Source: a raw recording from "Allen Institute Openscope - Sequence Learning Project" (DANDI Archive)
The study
Head-fixed mice on a running wheel passively watch three 2 s natural movie clips (A, B, C) while two-photon microscopy images four visual cortical areas at two depths each. Random-order sessions come before and after training on a fixed A-B-C sequence. The study asks whether cortical neurons come to predict a learned sequence.

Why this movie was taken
It is one excerpt of many, not chosen for its content. Awake male mouse 684475 (108 days, Cux2-CreERT2;Camk2a-tTA;Ai93, GCaMP6f in upper-layer excitatory neurons), after three training sessions, 12 min into a random-order session. Anteromedial area (AM), 260 µm deep. Left: fluorescence, fixed contrast. Right: dF/F against each pixel's median in this clip, 0% black to +39% white; flickering speckle is noise. 142 frames, 0 to 59.26 s, about 0.42 s apart (4 raw frames averaged); 1.21 µm pixels; one plane, motion-corrected by the authors, smoothed. Onsets (s): A -1.2, 8.8, 16.8, 26.8, 34.8, 44.8, 52.8, 54.8, 58.8; B 20.8, 30.8, 42.8, 56.8; C 0.8, 6.8, 10.8, 14.8, 18.8, 28.8, 32.8, 36.8, 38.8, 40.8, 48.8; A also 2.8; grey 4.8, 12.8, 22.8, 24.8, 46.8, 50.8. Recorded running speed about zero.

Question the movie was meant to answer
Which cells, if any, change brightness, when, and does this relate to the clips or grey screen?

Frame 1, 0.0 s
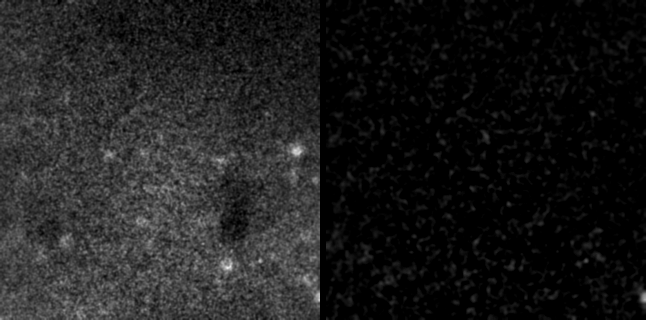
This patch of anteromedial cortex, a higher visual area, holds upper-layer excitatory neurons expressing GCaMP6f within a dense mesh of dendrites and axons. When a neuron fires, voltage-gated channels admit calcium, which binds the sensor and brightens it within a few hundred milliseconds; the signal then decays over roughly a second or less, longer after a burst. Brightness therefore reports recent spiking indirectly, and at 0.42 s per frame single spikes may be missed. The experiment asks whether neurons respond to clips A, B and C or to grey, and whether training on A-B-C has left predictive activity when the order is random.

The mouse is still and has been watching clip A for 1.2 s, with C due at 0.8 s. Most of the population is quiet: a few soma-sized bright spots stand out from diffuse neuropil, but most show no matching dF/F rise, so their brightness probably reflects high resting calcium or sensor content. The elongated dark gap is probably a blood vessel, or its shadow, which lacks sensor. One structure at the extreme lower corner is above its median, suggesting a neuron already active during A, although it is cut by the field edge, where residual motion can mimic activity. One presentation cannot establish tuning to A.

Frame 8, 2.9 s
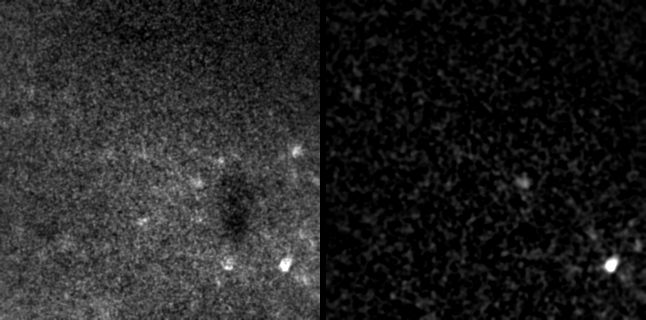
One neuron below and beside the vessel has just fired strongly, probably a burst. Its soma was indistinguishable from neuropil at 2.5 s, but by 2.9 s it is among the brightest cells and saturates the dF/F scale. Such a jump from a dim baseline fits low resting calcium followed by rapid influx and GCaMP6f binding. A second neuron, on the other side of the vessel, rises more weakly; it was already faintly raised at 2.5 s, before the clip changed.

Clip A replaced C at 2.8 s, so the abrupt image change may have driven the burst cell. The timing is tight, however: retina-to-cortex delay plus sensor rise take most of 0.1 s or more, and each frame averages 0.42 s, so spikes late in C or spontaneous firing remain possible. For the weaker neuron, the early start favours a late scene of C or chance firing.

The corner structure had faded by 0.8 s, then brightened again by 1.7 s, during C, and dimmed by 2.1 s. That weakens the case that it prefers A. Most other cells stayed quiet, as expected of sparse upper-layer firing.

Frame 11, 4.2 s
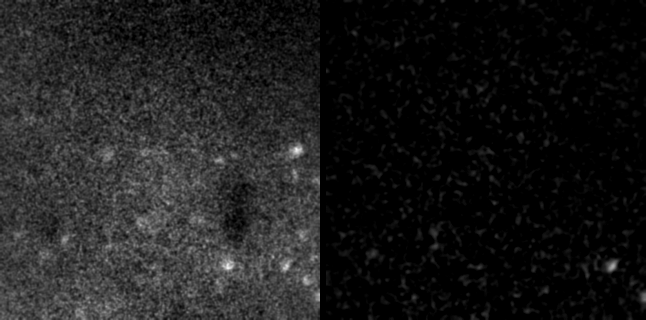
The strongly active neuron is now recovering, probably because its burst has ended and pumps and exchangers are clearing calcium while GCaMP6f releases it. Its soma stays saturated at 3.4 s, shrinks at 3.8 s and is down to about 20% above median by 4.2 s, although clip A continues until 4.8 s. So it did not fire steadily through A; it may have responded to the clip change or to an early scene, or fired by chance. Saturation hides its true peak and any early decay.

The weaker neuron across the vessel was already down by 3.4 s, consistent with few spikes. A neighbour touching the burst cell brightens briefly at 3.8 s, probably separate firing later in A. The corner structure also rises again at 3.8 s, its third rise, after one in A and one in C.

The resting cells keep steady contrast across these frames, so a focus change is unlikely to account for the weaker rises.

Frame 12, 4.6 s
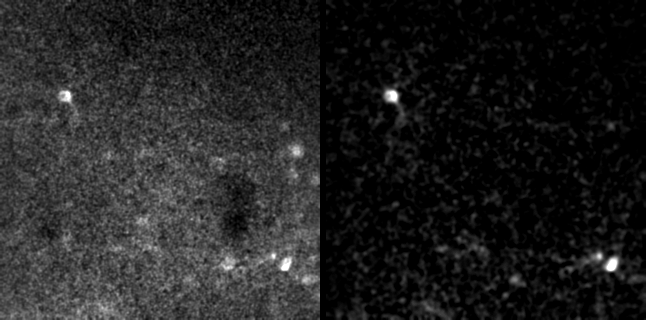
Two neurons fire strongly late in clip A. One, far from the vessel, could not be told from neuropil at 4.2 s; now its soma is bright, with a slightly dimmer interior consistent with a sensor-poor nucleus. A faint process leaving it has also brightened, probably a dendrite where back-propagating spikes open calcium channels. The burst cell beside the vessel, down to about 20% above median at 4.2 s, saturates again, so it has fired a second burst within the same clip, and its small neighbour brightens too. The corner structure is no longer raised.

These cells may follow particular scenes in A, or have fired spontaneously. Grey begins only at 4.8 s, so after visual delay and sensor rise it is an unlikely trigger, and anticipation cannot be judged from one event. The resting cells keep their contrast, so these large, selective rises are calcium entry rather than tissue movement.

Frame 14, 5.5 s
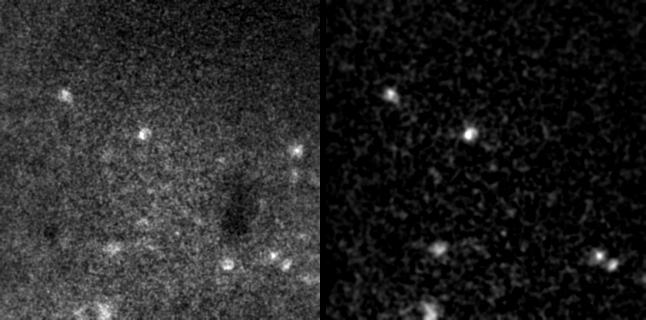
As clip A gives way to grey at 4.8 s, a different set of neurons becomes active while the late-A cells recover. A neuron in the middle of the field, between the vessel and the distant cell, rises weakly at 5.0 s and strongly by 5.5 s, so it probably kept firing or fired again after the screen went grey. A second, well away from the vessel, brightens at 5.0 s and holds a moderate level. A third, at the lower edge, was at baseline at 4.6 s and climbs over both frames.

These could be responses to A's offset, to its last scenes, or to the missing B that training would predict; chance firing is also possible, and one transition cannot separate them.

The distant cell's soma and process dim as calcium is cleared. The burst cell stays saturated at 5.0 s, then falls sharply. Its small neighbour peaks at 5.0 s and now outlasts it, supporting separate firing rather than spillover.

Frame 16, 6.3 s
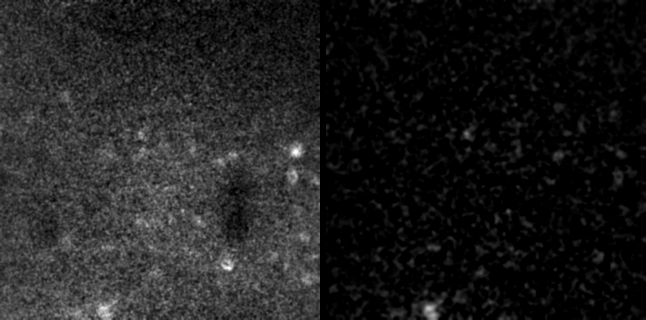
The active group falls almost silent before grey ends, so the uniform screen did not keep these neurons firing. The middle neuron and the cells well away from the vessel dim at 5.9 s and by 6.3 s are near baseline, the middle one last, as are the burst cell and its neighbour. Spiking has probably stopped or become too sparse to outpace calcium clearance. Activity therefore clustered around the A-to-grey change, which fits a response to late A or its offset; it does not exclude a brief response to the missing B.

The lower-edge neuron is the exception, still raised 1.5 s into grey, so it probably kept firing. A tiny spot beside the middle neuron brightens only at 5.9 s, possibly a dendrite or bouton, but one frame cannot establish this.

The last drop, more than half of the remaining signal within 0.4 s, is compatible with GCaMP6f once spiking stops. Resting cells hold their contrast, so there is no sign that a focus change exaggerated it.

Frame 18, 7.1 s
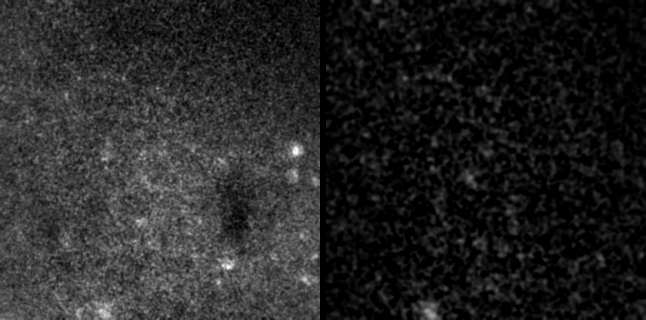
The population stays almost silent as grey gives way to clip C at 6.8 s, so this onset recruits no strong response here. By 7.1 s no soma has jumped as the burst cell did when A replaced C, although C has been on screen for only a few tenths of a second and a later or weak response could still emerge. A faint patch in mid-field and a short row of spots far from the vessel, perhaps a stretch of dendrite or axon, rise barely above noise and need further frames.

The lower-edge neuron brightens slightly again late in grey, at 6.7 s, then dims by 7.1 s without returning to baseline. About two seconds of elevation with a second small peak outlasts a typical GCaMP6f decay after a few spikes, so it probably fired repeatedly during grey and is now slowing or stopping. C may have suppressed it, but its firing could have ended by chance. A neuron just above the vessel does much the same more weakly, faintly raised at 6.3 to 6.7 s and gone by 7.1 s.

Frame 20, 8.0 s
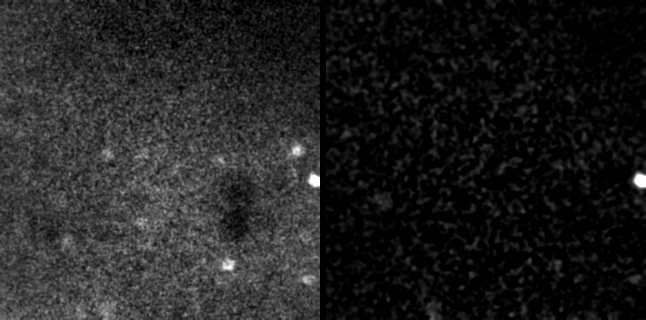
One neuron at the field edge, beyond the vessel, fires strongly partway into clip C. Its soma was barely distinguishable at 7.1 s but saturates the dF/F scale at 7.6 s. The saturated area is larger at 8.0 s, so calcium probably kept rising through repeated spikes rather than one brief burst. The bright resting cell beside it stays in place, so tissue motion is unlikely to explain the jump, although the edge cuts the soma. Starting some 0.4 to 0.8 s after C's onset at 6.8 s, this fits a response to a scene within C better than to the onset itself; chance firing remains possible.

A neuron far from the vessel shows a moderate, brief rise at 7.6 s, also 0.8 s into C, and is almost back by 8.0 s, suggesting only a few spikes. A resting-bright cell low at the field edge rises by nearly 20% at 7.6 s as well, probably modest firing. The lower-edge neuron finishes its decay, so its grey-period firing has not resumed during C. The faint row of spots seen at 7.1 s does not persist, so it was probably noise.

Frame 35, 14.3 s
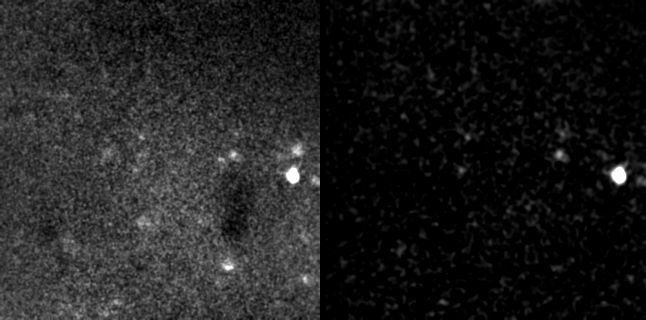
Activity passes between different neurons as clip A, clip C and then grey are shown, with no shared population response. The field-edge neuron keeps firing through most of A (still saturated at 9.7 s), peaks again at 10.5 s, and after a dip rises strongly at 11.8 s, 1.0 s into the next C, close to the phase of its first burst. The far neuron that rose 0.8 s into the previous C rises weakly in the same frame. Both fit a scene in C, although the edge cell also fired in A. The resting-bright cell low at that edge, raised on and off since 7.6 s, is already strongly active at 8.8 s, as A begins, then decays over more than a second, so A did not start it. The corner structure is raised late in A and at C's onset, again without clear preference.

Grey begins at 12.8 s. The middle neuron, which fired 0.7 s into the first grey, is strongly active again at 13.4 s, 0.6 s into this one, and largely recovers by 14.3 s. A neuron above the vessel rises from 13.0 s. The neuron beyond the vessel rises by 13.9 s and saturates by 14.3 s, probably in a burst well into grey. C's offset, an expected next clip or spontaneous firing could explain these; they show that grey does not silence this patch.

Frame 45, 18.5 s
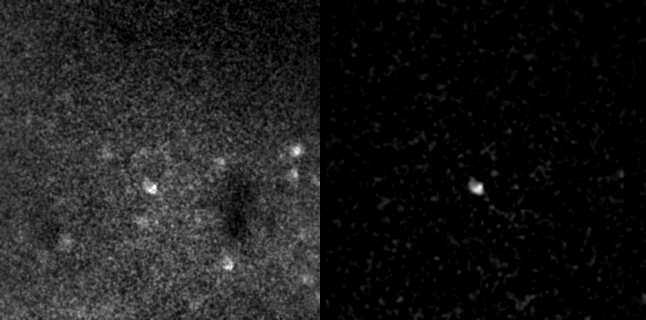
The neuron beyond the vessel stays highly active from grey, through clip C (14.8 s) and into A (16.8 s). Its signal saturates for about three seconds, too long for one burst, and the saturated area shrinks to a minimum at 16.0 s then expands by 16.4 s, so it probably fired again late in C. By 17.7 s it has dropped sharply, and by 18.5 s it is near baseline as calcium is cleared. Firing across three stimuli suggests a spontaneous or slowly sustained state rather than selectivity for one clip.

The field-edge neuron rises moderately and briefly at 15.6 s, 0.8 s into C. This is the third C in a row with a rise 0.8 to 1.0 s after onset, which supports a C-scene response, though it is much weaker now. The far neuron also rises, barely above noise, at 16.0 s.

Another mid-field neuron, not the one that fired after both grey onsets, is active by 18.1 s, 1.3 s into A, and brighter at 18.5 s. The burst cell and the distant cell, both strongly active late in the earlier A, do not fire strongly now, which weakens the case that they reliably follow its late scenes.

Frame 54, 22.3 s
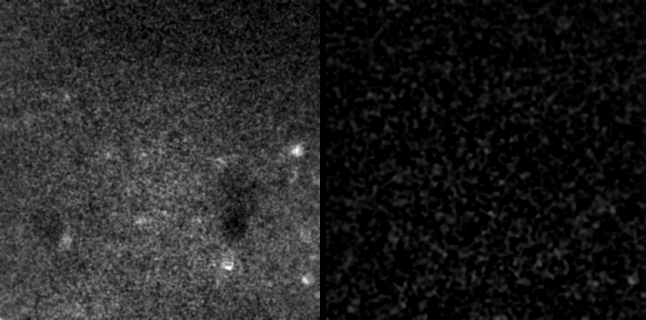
The patch goes from sparse activity during clip C to near silence during B, its first showing in this excerpt. The mid-field neuron, already active late in A, peaks at 18.9 s and stays bright at 19.3 s, 0.5 s into C. It probably fired again around the switch before calcium was cleared; its signal is weak by 19.8 s and nearly gone by 20.2 s. Because it began before C, C cannot have started its activity. The far neuron that rose during earlier C clips starts to rise again at 19.3 s, is moderately active at 19.8 s, 1.0 s into C, and is weak by 20.2 s, which suggests a few spikes. In all four C clips since 6.8 s it has now risen about 0.8 to 1.2 s after onset, two of them only weakly, so a scene in C is a good candidate cause. The field-edge neuron stays silent, which weakens the same case for it.

B replaces C at 20.8 s, and no soma shows a strong rise at 21.0, 21.9 or 22.3 s. Neither B itself nor its arrival out of trained order (after C rather than A) evokes an obvious response here, although weak firing would be missed. Only the resting-bright cell low at the field edge rises slightly at 21.9 s, probably modest firing.

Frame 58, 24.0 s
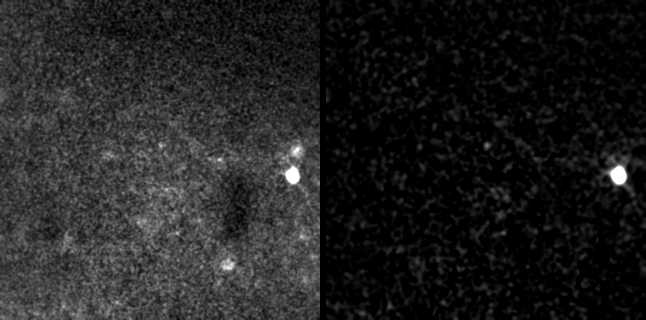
One neuron beyond the vessel fires strongly during grey, after B passed without an obvious response. Its soma shows no signal at 23.1 s, 0.3 s into grey, rises moderately by 23.5 s and saturates by 24.0 s. This two-step climb suggests that more spikes followed and calcium entry outpaced clearance. A faint process leaving the soma also brightens, probably a dendrite invaded by back-propagating spikes. The resting-bright cell beside it shows no comparable rise, so tissue motion is not the cause.

This is the neuron that became active in the previous grey period, at the same place in the field. A delayed response to the blank screen becomes more plausible, but no such burst was seen in the first grey period, and the cell also stayed active into C and A. B's offset, expectation of C after B, or spontaneous firing remain possible. The middle neuron, which fired within 0.7 s of the first two grey onsets, is silent here, so its link to grey or clip offset is not reliable. A tiny spot that lit in the first grey lights again at 24.0 s. The rest of the patch stays quiet, so grey recruits no broad response.

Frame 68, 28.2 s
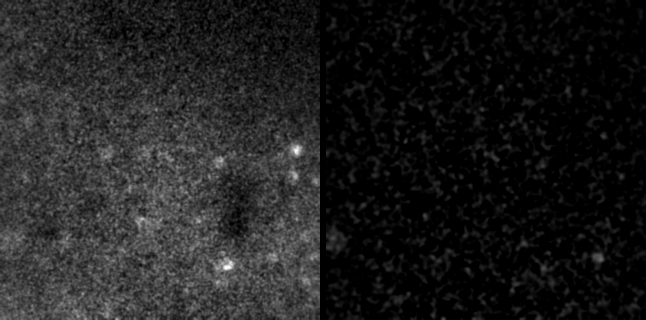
The neuron beyond the vessel keeps calcium high through most of the long grey period, then recovers around the switch to clip A. Its soma saturates from 24.0 to 26.5 s, too long for one burst to explain easily, so it probably kept firing while the screen was blank. The bright area has already shrunk at 26.9 s, only 0.1 s after A's onset, so spiking had probably slowed before A could act. Decay continues at 27.3 s, and by 28.2 s only its resting soma remains, as pumps and exchangers finish clearing calcium.

The roughly three-second active state resembles the one that began in the previous grey period, in the same cell. Two similar episodes make a grey-associated or offset response more plausible, but a slow spontaneous rhythm could also produce them.

The tiny mid-field spot lights again at 26.5 s, still in grey. The burst cell's small neighbour is weakly raised at 27.7 and 28.2 s, 0.9 to 1.4 s into A, close to the phase at which it first fired in the earlier A; the burst cell itself stays quiet. A patch at the opposite field edge rises too faintly at 28.2 s to call.

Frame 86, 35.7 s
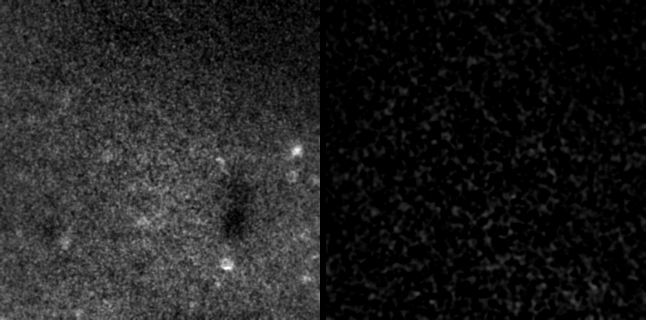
Single neurons take turns firing while A, C, B, C and A follow without a grey break. The burst cell's small neighbour, weakly raised late in A, falls back at 28.6 s, then rises clearly at 29.0 and 29.4 s, 0.2 to 0.6 s into C, and is near baseline by 29.8 s. Its weak rise at 28.2 s was therefore probably real firing, followed by a second event at the switch that C's onset may have driven. The far neuron that has risen in C stays silent in the C from 28.8 s and is only faint at 33.6 s, so its response is not reliable.

The resting-bright cell low at the field edge rises weakly at 31.9 s, 1.1 s into B, the same phase as its slight rise in the earlier B, which hints at a weak response to B. It then saturates at 33.2 s, 0.4 s into C, probably in a burst, before falling by 34.5 s and reaching baseline by 35.7 s as calcium is cleared. B-to-C is a trained transition, but this cell was also strongly active around a C-to-A switch (8.8 s). A response to clip change or chance firing therefore fits as well as sequence learning. No soma is clearly active 0.9 s into the final A.

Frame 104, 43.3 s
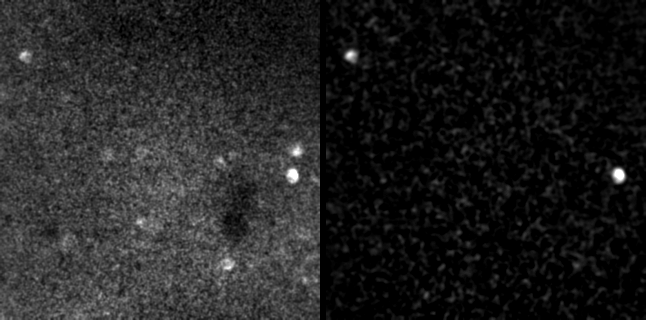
The neuron beyond the vessel enters another highly active state, this time without a grey screen. It stays quiet through the first C (36.8 s) and the second, is weakly raised in the frame at the third C's onset (40.8 s), starts to saturate at 41.2 s and has a bright process by 42.0 s. The rise sits too close to that onset to say whether C drove it. Its soma is still saturated but smaller at 43.3 s, 0.5 s into B, so firing has probably slowed while calcium clears. The same cell was active in the two earlier grey periods, so grey is not required, and a slow spontaneous or internally driven rhythm becomes more plausible.

The far neuron that follows C rises moderately at 37.8 s, 1.0 s into the first C, and again early in the second (39.1 s), but not in the third. A neuron on the near side of the vessel peaks at 41.2 s after starting around the C-to-C switch and is almost gone by 41.6 s.

A neuron in the far corner, across the field from the vessel, rises weakly at 41.2 to 41.6 s, is silent at 42.0 s and strongly active at 43.3 s. It may respond to B or to C's offset, or fire by chance.

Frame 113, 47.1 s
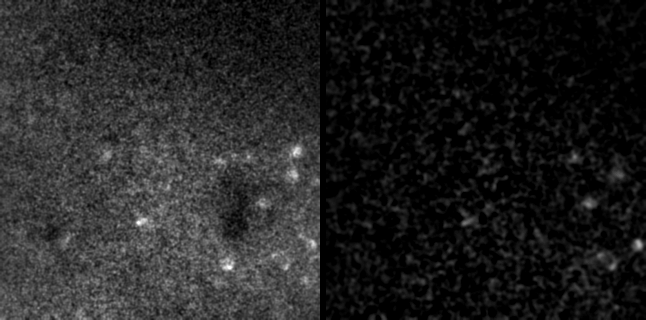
The two active neurons recover during B, then the neuron beyond the vessel fires again in A. Both it and the far-corner neuron dim by 43.7 s and reach baseline by 44.6 s, while B is still on, so neither fires steadily through the clip. At 45.4 s, 0.6 s into A, the neuron beyond the vessel saturates again, with a short extension that may be a proximal dendrite. Its signal is almost gone by 45.8 s, so this was probably one brief burst rather than another three-second state. The bright cell beside it stays steady, which argues against motion. A-driven firing is possible, but activity in C and grey still argues against simple A selectivity.

The burst cell, quiet since the first A-to-grey change, is weakly raised (about 10%) from 45.0 s to the end of A, so it fires modestly in this clip again, and an edge cell is raised from 45.4 s. At 47.1 s, 0.3 s into grey, somata above and beside the vessel also rise weakly and the edge cell brightens. The resting cells do not change, so this looks like modest firing in several neurons around A's end.

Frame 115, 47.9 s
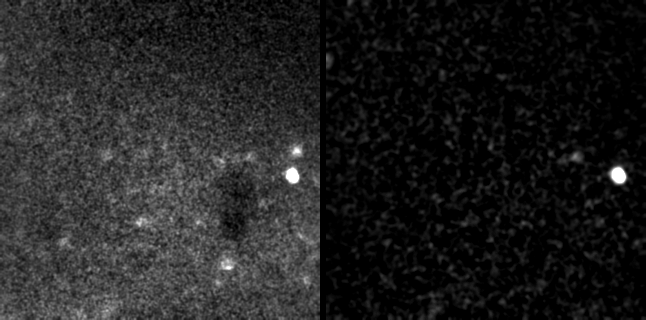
The neuron beyond the vessel fires strongly again as the screen stays grey, just over 2 s after its burst in A. It was only weakly raised at 47.1 s, then its soma saturates at 47.5 s, 0.7 s into grey, and stays saturated at 47.9 s. The bright cell beside it shows no matching rise, so this is real calcium entry. Faint processes leaving the soma at 47.5 s have gone by 47.9 s. Thin dendrites probably clear calcium faster than the soma, because of their high surface-to-volume ratio; the clipped soma signal hides how much it has fallen itself.

This is its third strong rise during grey, which strengthens a grey or offset association. But it did not burst in the first grey period and has fired during clips, so internally driven activity remains possible.

The other weak rises are fading by 47.9 s, after the cell beside the vessel stayed up through 47.5 s; only the neuron above the vessel holds its level. The burst cell has returned to baseline. A few spikes in each cell around the A-to-grey change would explain this.

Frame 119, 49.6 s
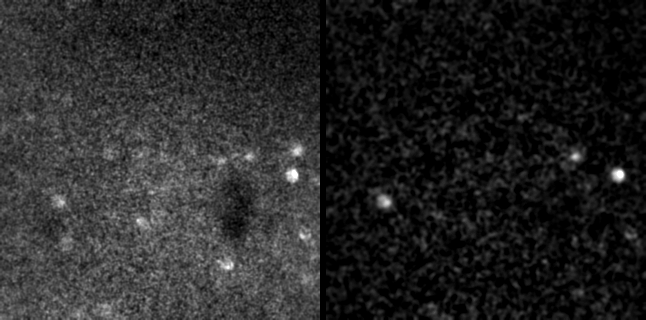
The neuron beyond the vessel recovers from its grey-period burst as a different cell becomes active in clip C. Its soma is saturated from 47.5 s, but the saturated area shrinks after 48.3 s and only the soma centre is still saturated at 49.6 s. Firing had probably slowed around or before C's onset at 48.8 s, so this gives no good evidence that C suppressed it.

The far neuron that rose in earlier C clips shows nothing at 49.2 s and is active by 49.6 s, 0.8 s into C, its strongest rise yet. It sits at the same place as the cell that rose at 7.6, 11.8, 19.8 and 37.8 s, each 0.8 to 1.0 s into C, so it probably follows a scene in C, though not at every showing.

The neuron above the vessel dips at 48.8 s and is stronger by 49.6 s, suggesting modest firing that spans grey and C. A soma beside the vessel, already active as grey began, rises once more at 48.3 s, and another cell near the field edge peaks weakly at 49.2 s; few spikes would explain either.

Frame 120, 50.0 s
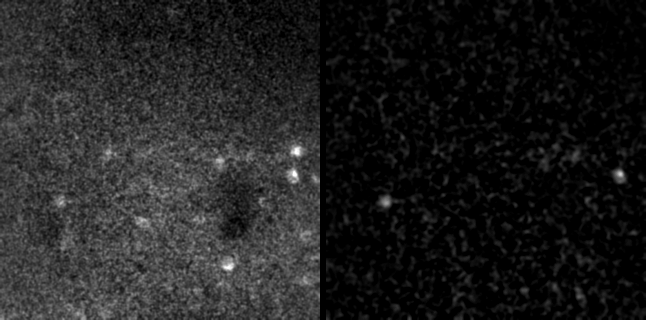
No new neuron joins in as clip C passes its midpoint, and the active cells are recovering. The neuron beyond the vessel loses much of its remaining signal: its soma centre was still saturated at 49.6 s, and by 50.0 s it is only moderately raised. Calcium clearance now outpaces any remaining spiking, ending another active state of roughly two to three seconds.

The far neuron dims by about a quarter, as expected if it fired a few spikes about 0.8 s into C and then slowed. It does not build up as a cell firing steadily through C would.

The neuron above the vessel loses more than half of its signal within one frame, and the edge cell's weak rise also disappears. Resting cells keep their brightness and contrast, so a focus change is unlikely; a fall this quick is compatible with GCaMP6f once firing stops. It is still poor evidence that C silenced the neuron, which was firing only modestly and had fluctuated through grey.

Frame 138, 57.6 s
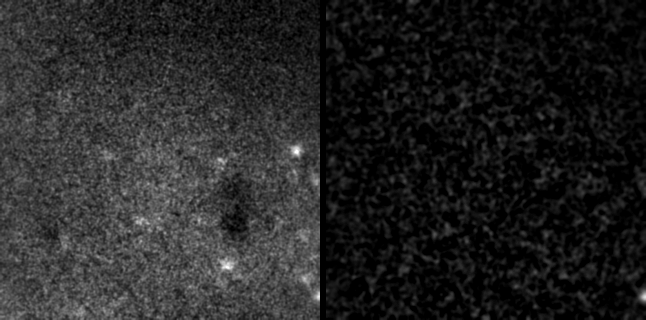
The neuron beyond the vessel stays near baseline through this grey period (50.8 to 52.8 s), when a burst like its earlier ones should have been visible. This weakens the case that grey or clip offset drives it; it may have been refractory after its recent burst, or follow an internal rhythm. The far neuron is silent again. The neuron on the near side of the vessel rises at 50.9 s, as C ends, as it did late in C before 2.9 s and at the C-to-C switch near 41 s; it may follow C's end, though most C clips ended without a clear rise. The neuron above the vessel is weakly raised through much of grey and gone by 53.8 s.

Clip A then plays twice. The far-corner neuron saturates at 53.8 s, 1 s into the first A, and is nearly recovered by 55.1 s; two cells well away from the vessel rise at 54.2 s. In the second A none of these rises. Instead the field-edge neuron fires at 55.5 s, 0.7 s into A, its first strong burst since the early C and A clips, so it is not selective for C.

By 56.3 s the corner structure is active, and it remains so at 57.6 s, 0.8 s into B. Because it began in A, B did not start it, and it has now been active during A, B and C, against simple clip selectivity.

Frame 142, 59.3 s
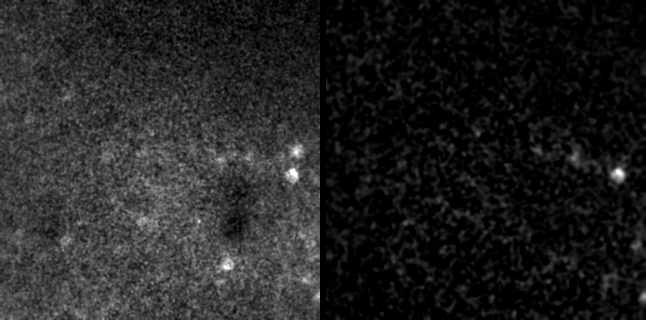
The neuron beyond the vessel fires strongly as the excerpt ends. Its soma shows no rise at 58.8 s but saturates by 59.3 s, within about 0.5 s of A's onset, while the bright cell beside it barely changes, so this is real calcium entry. Fainter signal stretching toward the vessel may be its dendrite, or weak firing in the neuron above the vessel.

Both A clips that follow B here (44.8 and 58.8 s) brought a burst in apparently this cell, as did grey after B; no such burst was noted when B was followed by C, the trained order. This could hint at a response to a broken expectation, but the cases are few and the cell also fires in C and in grey after C or A. Internally driven bursting therefore remains plausible.

The corner structure had recovered during B, nearly gone by 58.0 s and silent by 58.4 s. Its faint return at 59.3 s is too weak and too near the edge to interpret.

